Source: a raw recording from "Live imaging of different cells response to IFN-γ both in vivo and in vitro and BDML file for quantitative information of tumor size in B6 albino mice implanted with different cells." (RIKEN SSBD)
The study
Mouse tumour lines carry an interferon sensing probe in which GAS or ISRE response elements drive an mCherry-Akaluc luciferase fusion. The collection follows the probe in culture and in tumours in mice, with knockouts made in the implanted cells, not the hosts.

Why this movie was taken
It is one session of a B16F10 melanoma cohort imaged on days 3 to 7, so the sessions are not independent replicates. Anaesthetised B6 albino mice lie in two rows, 5 days after subcutaneous implantation. Upper row: parental cells; lower row: Ifngr1-/- (IFN-γ receptor knockout) cells. GAS is on the left and ISRE on the right of each row, probably three mice each (sides inferred). Left panel: lit reference image. Right panel: luminescence, black-red-yellow-white, square-root scale, baseline-subtracted and lightly smoothed, fixed contrast. 109 frames, 30 s apart, 0 to 54.1 min; frames 11-18 are black filler for a pause (4.5 to 9.1 min). AkaLumine-HCl was injected intraperitoneally at about 5 min, inferred to be during the pause; exact times per mouse are unknown. Changes over minutes mainly reflect substrate supply; tumour size and depth also affect brightness. Nominally 500 µm per pixel (unverified).

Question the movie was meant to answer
Where and when is luminescence detected around substrate injection, and does it differ between mice, reporters or genotypes?

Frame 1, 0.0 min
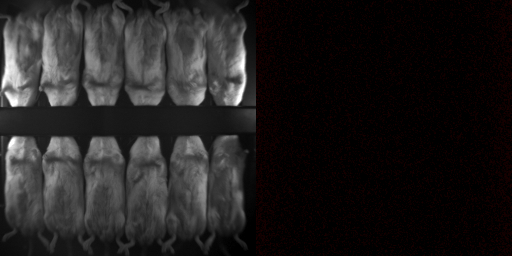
Each of these twelve anaesthetised mice, heads toward the central bar, carries a five-day-old B16F10 melanoma graft whose tumour cells act as interferon sensors. Host lymphocytes, mainly NK and T cells, are the usual source of IFN-γ in tumours. In a parental tumour cell, IFN-γ binds IFNGR1/IFNGR2, JAK1 and JAK2 phosphorylate STAT1, and STAT1 dimers bind GAS elements and drive mCherry-Akaluc. ISRE elements answer chiefly to the STAT1-STAT2-IRF9 complex downstream of type I interferon, and also to IRF1, which IFN-γ induces. The Ifngr1-/- cells in the lower row cannot sense IFN-γ directly, though their hosts can still make and sense it, and type I signalling should remain intact.

Akaluc emits light only where AkaLumine, ATP and oxygen meet the enzyme, so the injection will reveal reporter protein accumulated over previous hours rather than interferon arriving in these minutes.

At present the enzyme has no new substrate: no mouse of either genotype or reporter shows a luminescent focus, only scattered noise. This darkness therefore says nothing about interferon signalling. It shows no detectable light left from any earlier session's substrate, although baseline subtraction could hide a faint remnant. The fur also conceals the tumours, so their sizes cannot be judged here.

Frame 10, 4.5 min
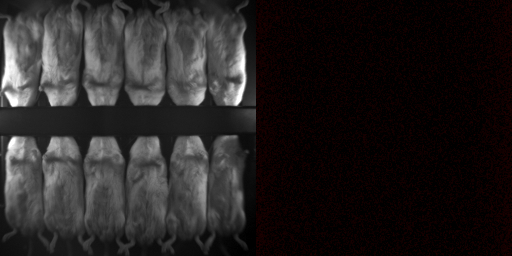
The tumour cells stay dark through the last minutes before the pause in which substrate was probably injected. No mouse of either genotype or reporter develops a luminescent focus, and the faint speckle stays scattered, without gathering over any body. Any Akaluc the grafts have built up is still idle for want of AkaLumine, so parental and Ifngr1-/- tumours cannot yet be told apart.

The steady darkness adds one thing to the first frame: no mouse begins to glow detectably on its own over these 4.5 minutes. A focus that appears after the pause can therefore be credited to substrate reaching enzyme already in the cells, rather than to a rise already under way. The mice hold their posture, as expected under anaesthesia, so a later focus should be assignable to an individual animal, provided handling during the injection does not shift them.

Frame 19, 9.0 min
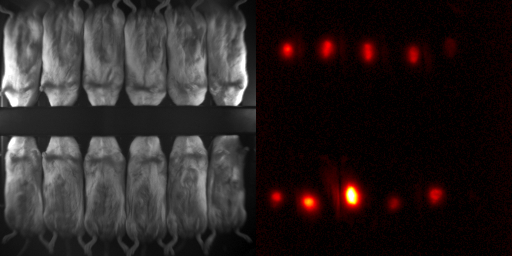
Tumour cells in ten of the twelve mice are now converting substrate into light, so AkaLumine has very probably crossed from the peritoneum into the blood and reached Akaluc already made in the grafts. Each clear focus is compact and lies on the same flank, facing opposite ways in the two rows, as expected for implanted tumours. Onset fell within the pause, so its order is lost.

Ifngr1-/- tumours glow too, and the third knockout mouse, on the inferred GAS side, is the brightest of all (the faint haze on its neighbour is probably its light reflected). Direct IFN-γ sensing therefore cannot explain all the reporter enzyme. Basal promoter activity, or STAT activation by other cytokines, could supply it.

The last mouse on the ISRE side of each row remains essentially dark, and the fifth parental tumour is faint. These mice may simply have been injected later. Tumour size, depth and blood supply also differ, so brightness cannot yet rank genotypes or reporters.

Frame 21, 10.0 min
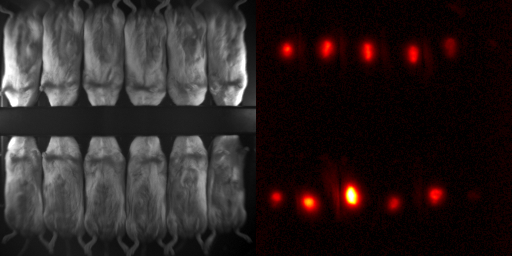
AkaLumine is still arriving in most grafts, and tumour cells of both genotypes gain light within one minute. The rise is steepest on the inferred ISRE side: the fifth parental tumour brightens about fourfold, the fourth parental and fourth knockout tumours at least double, and the fifth knockout tumour nearly doubles. The last knockout mouse now shows a weak focus on the expected flank, so its graft does hold some Akaluc and was late or weak rather than empty. The last parental mouse has at most a trace.

The second and third parental tumours, on the inferred GAS side, are filling too, by roughly half and three quarters, while the first and second knockout tumours gain less than a tenth. The brightest knockout core is at the top of the scale and could hide a change.

The relative rise grows along both rows, which supports staggered injection, probably from the GAS end. Slower peritoneal uptake or poorer tumour perfusion could contribute in single animals. Transcribing and translating new reporter takes far longer than this, so the rise is not a fresh interferon response, and reporters still cannot be compared fairly.

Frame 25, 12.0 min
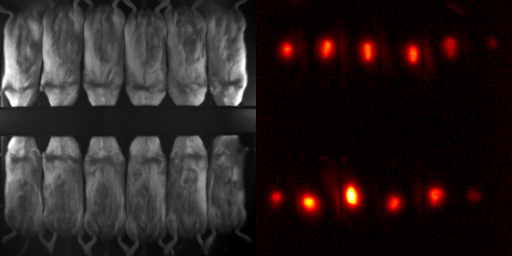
AkaLumine has now reached Akaluc in all twelve grafts. The last parental tumour, at most a trace before, gains a weak but persistent focus on the expected flank, so its cells do hold some reporter enzyme. Its knockout counterpart strengthens about fivefold. The fourth and fifth parental and fourth knockout tumours at least about double in these two minutes, and the second and third parental and the second and fifth knockout tumours gain roughly half, so filling continues on both inferred reporter sides. Peritoneal uptake and blood delivery probably still exceed substrate loss there.

The third knockout tumour behaves differently: its total light is already falling, by about a tenth, while most of its neighbours fill. It has passed its peak early, and the first knockout tumour is close to its own.

Delay no longer accounts for a wholly dark graft, but the two end mice remain far dimmer than the rest and are still climbing fast. Late injection, poor perfusion, fewer tumour cells or less Akaluc per cell all remain possible. Because this pair includes both genotypes, their dimness cannot be assigned to loss of IFNGR1.

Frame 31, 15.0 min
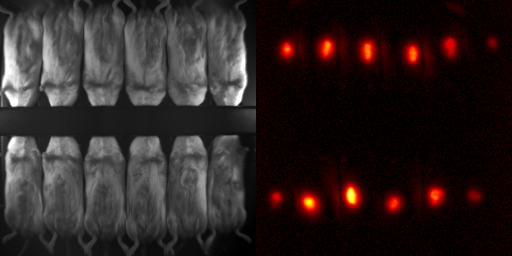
The grafts are now out of step: substrate loss clearly exceeds supply in the brightest one while most others are still filling or near their peaks. The third knockout tumour loses about a quarter of its light in these three minutes. AkaLumine there is probably being consumed or cleared faster than blood replaces it; falling oxygen or ATP, or product inhibition of Akaluc, could contribute. Loss of the reporter protein is unlikely this quickly. The first four parental tumours and the fifth knockout tumour gain another sixth or so, the fifth parental tumour gains about half, and the first, second and fourth knockout tumours are close to balance.

Both end mice more than double, one of each genotype, so substrate is still reaching them and their dimness is not yet a measure of their reporter content.

The fifth knockout tumour glows unevenly, with bright lobes around a dimmer notch. The end nearer the tail is gaining relative to the end nearer the head, so delivery of substrate within the graft may differ as well as cell density, fur or melanin.

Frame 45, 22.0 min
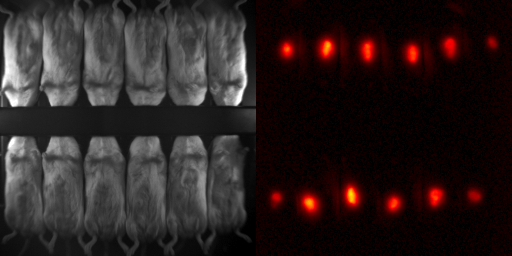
Substrate loss now exceeds supply in several grafts of both genotypes while others still build. The third knockout tumour loses nearly half its light over these seven minutes, and the second knockout and third and fourth parental tumours about a quarter, so the decline is not tied to loss of IFNGR1. AkaLumine fell by half in about 40 min in serum in other mice [PMC4911627], whereas the third knockout tumour halves in about seven. Clearance from blood at that rate would not explain its fall alone; redistribution early after the dose, local consumption, product inhibition or falling oxygen may add to it.

Meanwhile both end mice on the inferred ISRE side, one of each genotype, gain more than half again, though they remain the dimmest. Late injection or slow uptake and perfusion probably contributes to their dimness.

The first knockout tumour also dims a little, the second parental and fourth knockout tumours hold, and the fifth parental tumour still gains. In the fifth knockout tumour, the end nearer the head dims while the end nearer the tail keeps its light, so the glow is shifting within the graft. Because grafts peak at different times, one shared time point would misrank their reporter content.

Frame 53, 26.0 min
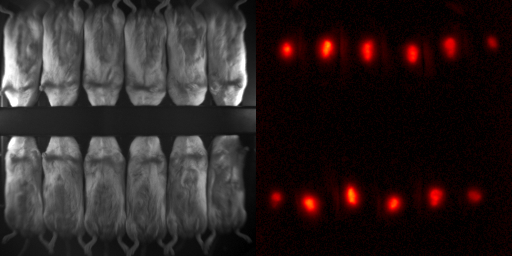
Substrate loss now outweighs supply in most grafts, strong and moderate alike. Over these four minutes the third knockout tumour loses about a quarter of its light, with swings up and down on the way, and the third and fourth parental and second and fifth knockout tumours each lose about a fifth. The second parental tumour, which had held until now, falls by about a tenth. Falling AkaLumine in the blood is a likely shared cause. Self-limitation in Akaluc-rich cells is possible but not shown, because moderate tumours of both genotypes fade by similar fractions.

The two dim end mice no longer gain clearly, so their slow filling has probably neared a plateau. Delay alone therefore explains less of their dimness; fewer tumour cells, less Akaluc per cell, a deeper graft or poor perfusion remain open. The fourth knockout tumour holds.

The total light from the six parental and the six knockout grafts is now about equal, though it was far higher in the knockout row at 12 minutes. That excess came mainly from one animal, and its disappearance says nothing about interferon signalling.

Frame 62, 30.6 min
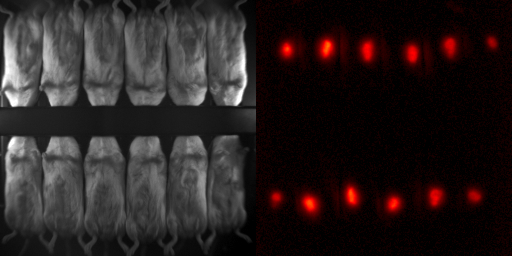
AkaLumine loss continues to outrun supply in most grafts. Over four and a half minutes most parental tumours and the second, fourth and fifth knockout tumours lose about an eighth to a fifth of their light, and the third knockout tumour about a quarter, still the fastest by fraction. The last knockout tumour, by contrast, gains about a fifth and passes the first knockout tumour, so substrate still gathers slowly there; the last parental tumour stays on a plateau. In other mice, AkaLumine gave a stable glow from subcutaneous tumours [PMC4911627], but its Akaluc signal in lung-lodged cells peaked early and then dropped rapidly after intraperitoneal injection [PMC8803776]. The fading here is therefore not unusual.

Parental and Ifngr1-/- tumours overlap in brightness, each row including strong and weak grafts, and neither inferred reporter group is uniformly brighter. Basal reporter activity or IFN-γ-independent signalling may supply much of the Akaluc on day 5, or IFN-γ may be scarce. Because each graft sits at a different point of its own rise and fall, and tumour size and depth are unknown, a modest IFNGR1-dependent share could still be hidden.

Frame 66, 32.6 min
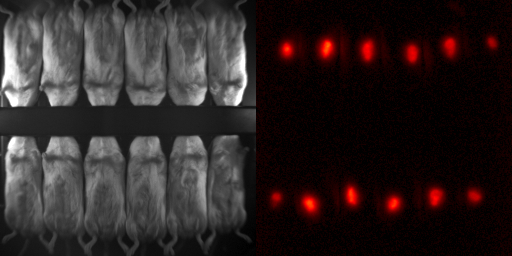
Most grafts of both genotypes dim too little in these two minutes to separate loss of AkaLumine from ordinary fluctuation between exposures. The third knockout tumour is the exception: it loses about a sixth of its light, so its supply is still falling well behind its loss. The last knockout tumour moves the other way and gains slightly to its brightest so far, while the last parental tumour stays level. Late substrate is therefore still reaching one weak graft while the formerly strongest one empties.

The mice keep their posture, so movement is unlikely to explain these opposite trends. In the fifth knockout tumour, light continues to shift from the end nearer the head toward the end nearer the tail, although the animal is still. The persistent glow shows that tumour cells still have Akaluc, substrate, oxygen and ATP together; it cannot show whether interferon is acting on them now. The overlap between parental and Ifngr1-/- tumours is unchanged.

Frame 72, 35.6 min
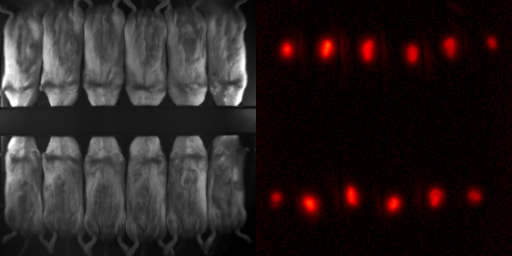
The grafts of both genotypes keep drawing on a shrinking AkaLumine supply. Over three minutes the fourth parental and fifth knockout tumours lose about a sixth of their light and the second and third knockout tumours about a tenth, with smaller losses in most others. The last knockout tumour has now passed its late peak and drops by about a fifth, while the last parental tumour stays on its plateau. With the mice still, slow clearance of substrate is the simplest shared reading, although falling oxygen or ATP cannot be excluded. The third parental tumour briefly holds or rises, so local delivery probably varies from graft to graft.

The first knockout tumour, on the inferred GAS side, is now dimmer than the last knockout tumour at the ISRE end. It filled early and was weak even at its peak, so injection order alone cannot explain its weak light. Fewer tumour cells, a deeper graft, poorer perfusion or less Akaluc per cell are likelier in this animal. Other knockout tumours remain strong, so this single weak graft is not evidence of an IFNGR1 effect.

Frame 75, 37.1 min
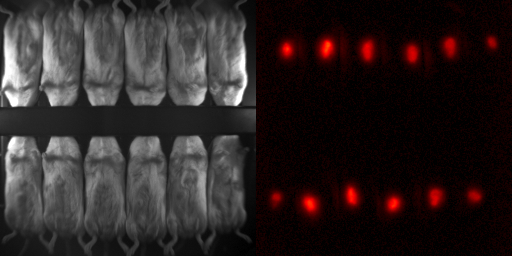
The tumour cells of all twelve grafts keep emitting, and over 90 seconds most change too little to separate slow AkaLumine loss from fluctuation. The third parental tumour is the exception. After a brief rise it loses about a fifth of its light, more than successive exposures vary, and it does so smoothly over several exposures. Both ends of this graft dim together and the mouse does not move, so a passing change in local blood flow, oxygen or substrate delivery is a reasonable guess. Other grafts do not follow it, which argues against a change in the camera.

Tumour cells elsewhere must still have enough oxygen and ATP to run Akaluc, and no graft goes dark. A short swing in one parental tumour reveals nothing about interferon, because enzyme made over hours cannot be lost and regained in a minute. The overlap between genotypes and inferred reporter groups remains.

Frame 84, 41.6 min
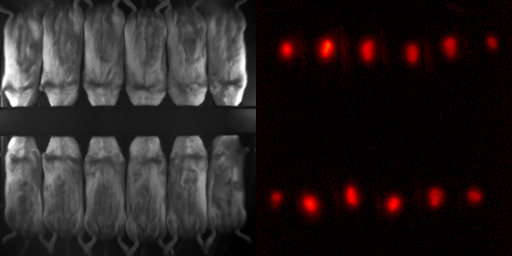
AkaLumine loss exceeds supply in grafts on both inferred reporter sides. Over these 4.5 minutes the third and fifth knockout and fourth parental tumours lose about a sixth of their light, and the first parental and first and second knockout tumours about a tenth. The fifth parental and fourth knockout tumours lose slightly less, and the second parental and both end tumours change least. Each loss is gradual, and the third parental tumour again swings up and back while drifting little overall.

Fading in strong, moderate and weak tumours of both genotypes favours a shared cause, most simply AkaLumine clearing from the blood, over self-limitation confined to the most Akaluc-rich cells. A slow fall in oxygen or ATP under long anaesthesia could also contribute. The spread in rates means each graft also has its own supply, retention or consumption.

The fifth knockout tumour now shines more from the end nearer the tail than from the end nearer the head, the reverse of its early pattern. Nothing here separates parental from Ifngr1-/- cells: their brightness still overlaps.

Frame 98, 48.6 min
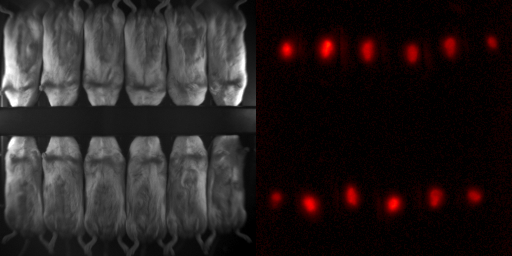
AkaLumine loss keeps exceeding supply in tumours of both genotypes, by amounts that differ widely between grafts. Over seven minutes the third knockout and third parental tumours lose more than a quarter of their light, and the second, fourth and fifth parental and first, second and fifth knockout tumours about a fifth. The two end tumours lose less than a tenth, and the first parental and fourth knockout tumours almost nothing.

The decline is gradual, with no sudden step to darkness in any animal, and it affects strong and weak grafts alike. Falling blood AkaLumine is the likeliest shared cause, while reduced oxygen or ATP under long anaesthesia remains possible. Uneven fading may reflect differences in injection time, perfusion or substrate retention.

All twelve grafts still emit, and the fifth knockout tumour keeps losing light faster at the end nearer the head than at the end nearer the tail. Parental and Ifngr1-/- brightness still overlaps, and shared fading gives no sign that interferon signalling is falling.

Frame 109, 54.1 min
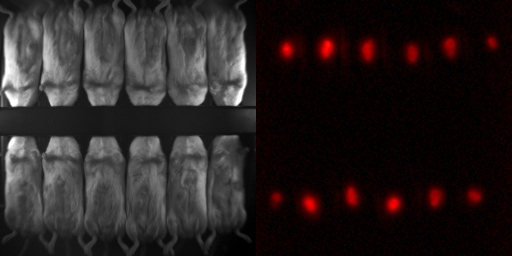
The grafts of both genotypes keep losing AkaLumine faster than blood supplies it, and the slow fading continues to the end of the recording. The fourth parental tumour loses about a fifth of its light over these 5.5 minutes, and the fifth parental and first, third and fifth knockout tumours roughly a tenth to a sixth. The first and third parental tumours hold best, and the rest dim slightly. The drift is gradual, so substrate clearance remains likelier than a sudden loss of perfusion, though slowly falling oxygen or ATP cannot be excluded.

The third knockout tumour, the brightest at 9 minutes, has lost more than nine tenths of its light and is now dimmer than its second and fourth counterparts, so the ranking of animals depends on when they are sampled. The late-filling end tumours keep well over half of their own peaks.

All twelve grafts still emit about 45 minutes after light first appeared. Akaluc is therefore present in Ifngr1-/- as well as parental cells, with overlapping brightness and no consistent reporter difference. An IFNGR1-dependent share is neither shown nor excluded without tumour size, depth and baseline reporter activity.

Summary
B16F10 cells carry GAS or ISRE elements that drive mCherry-Akaluc when STAT or IRF factors bind them. Akaluc accumulates over hours but emits only with AkaLumine, oxygen and ATP, so minute-scale changes here mainly track substrate. All grafts were dark from 0 to 4.5 min, before substrate. By 9.0 min, after the pause, ten of twelve mice had compact flank foci consistent with the grafts. From 9 to 12 min light rose on both inferred reporter sides, proportionally most toward the ISRE end, probably because injections were staggered, and by 12 min all twelve grafts emitted. Peaks were spread out: at or before about 10 min in the third Ifngr1-/- tumour, about 12 to 22 min in most others, and a plateau from about 22 min or a peak near 32 min in the two end mice. Each graft then faded gradually at its own pace, with no general plateau. By the end the third Ifngr1-/- tumour kept under a tenth of its peak, most others a fifth to three fifths, and the end mice two thirds or more. AkaLumine clearance is the simplest shared cause. All twelve grafts still emitted at 54.1 min.

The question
The movie answers this partly. Where and when is clear: no focus at 0 or 4.5 min, ten flank foci at 9.0 min and all twelve at 12.0 min, persisting to 54.1 min. True onset order was lost in the pause. Mice clearly differ in brightness and timing: compare the third knockout tumour at 12, 26 and 54.1 min with the late, weak end mice. No consistent genotype or reporter difference is visible. At 12 min the knockout row emitted about twice as much as the parental row, but mainly because of one animal; the rows were about equal from 26 min, and individual brightness overlapped at 26, 37.1 and 54.1 min. With probably three mice per group, inferred sides, and unknown injection times and tumour sizes, a modest IFNGR1 effect is neither shown nor excluded.

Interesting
1. Ifngr1-/- tumours emit as readily as many parental ones. Basal promoter activity, type I interferon or other STAT-activating cytokines could supply the Akaluc. The emission is certain, its cause unknown. Test with Ifnar1 or Stat1 knockout cells, a minimal-promoter control, and a constitutive second luciferase to normalise for cell number.

2. The third knockout tumour started far brighter than any other, halved in about seven minutes between 15 and 22 min, and ended below its second and fourth counterparts. AkaLumine's serum half-life was about 40 min in other mice [PMC4911627], so blood clearance at that rate would not explain this alone. The mouse at that place did not stand out this way on days 3, 4 or 6, which suggests unusual substrate delivery in this session, if the mice kept their order. I am confident of the crossover, not of the mechanism. Test with timed injections, blood and tumour AkaLumine measurements, perfusion imaging and a second dose; renewed light would favour substrate depletion.

3. Light shifted within the fifth knockout tumour. Its end nearer the head filled and faded first, and its end nearer the tail was about a quarter as bright early but brighter by the end, although the animal lay still. Most other grafts showed a weaker shift in the same direction. Uneven perfusion could cause this; regional differences in Akaluc, consumption or oxygen could contribute. A fixed pattern of cells, fur or melanin could not by itself. Test with perfusion imaging during the session and sections for mCherry, CD31 and pimonidazole.

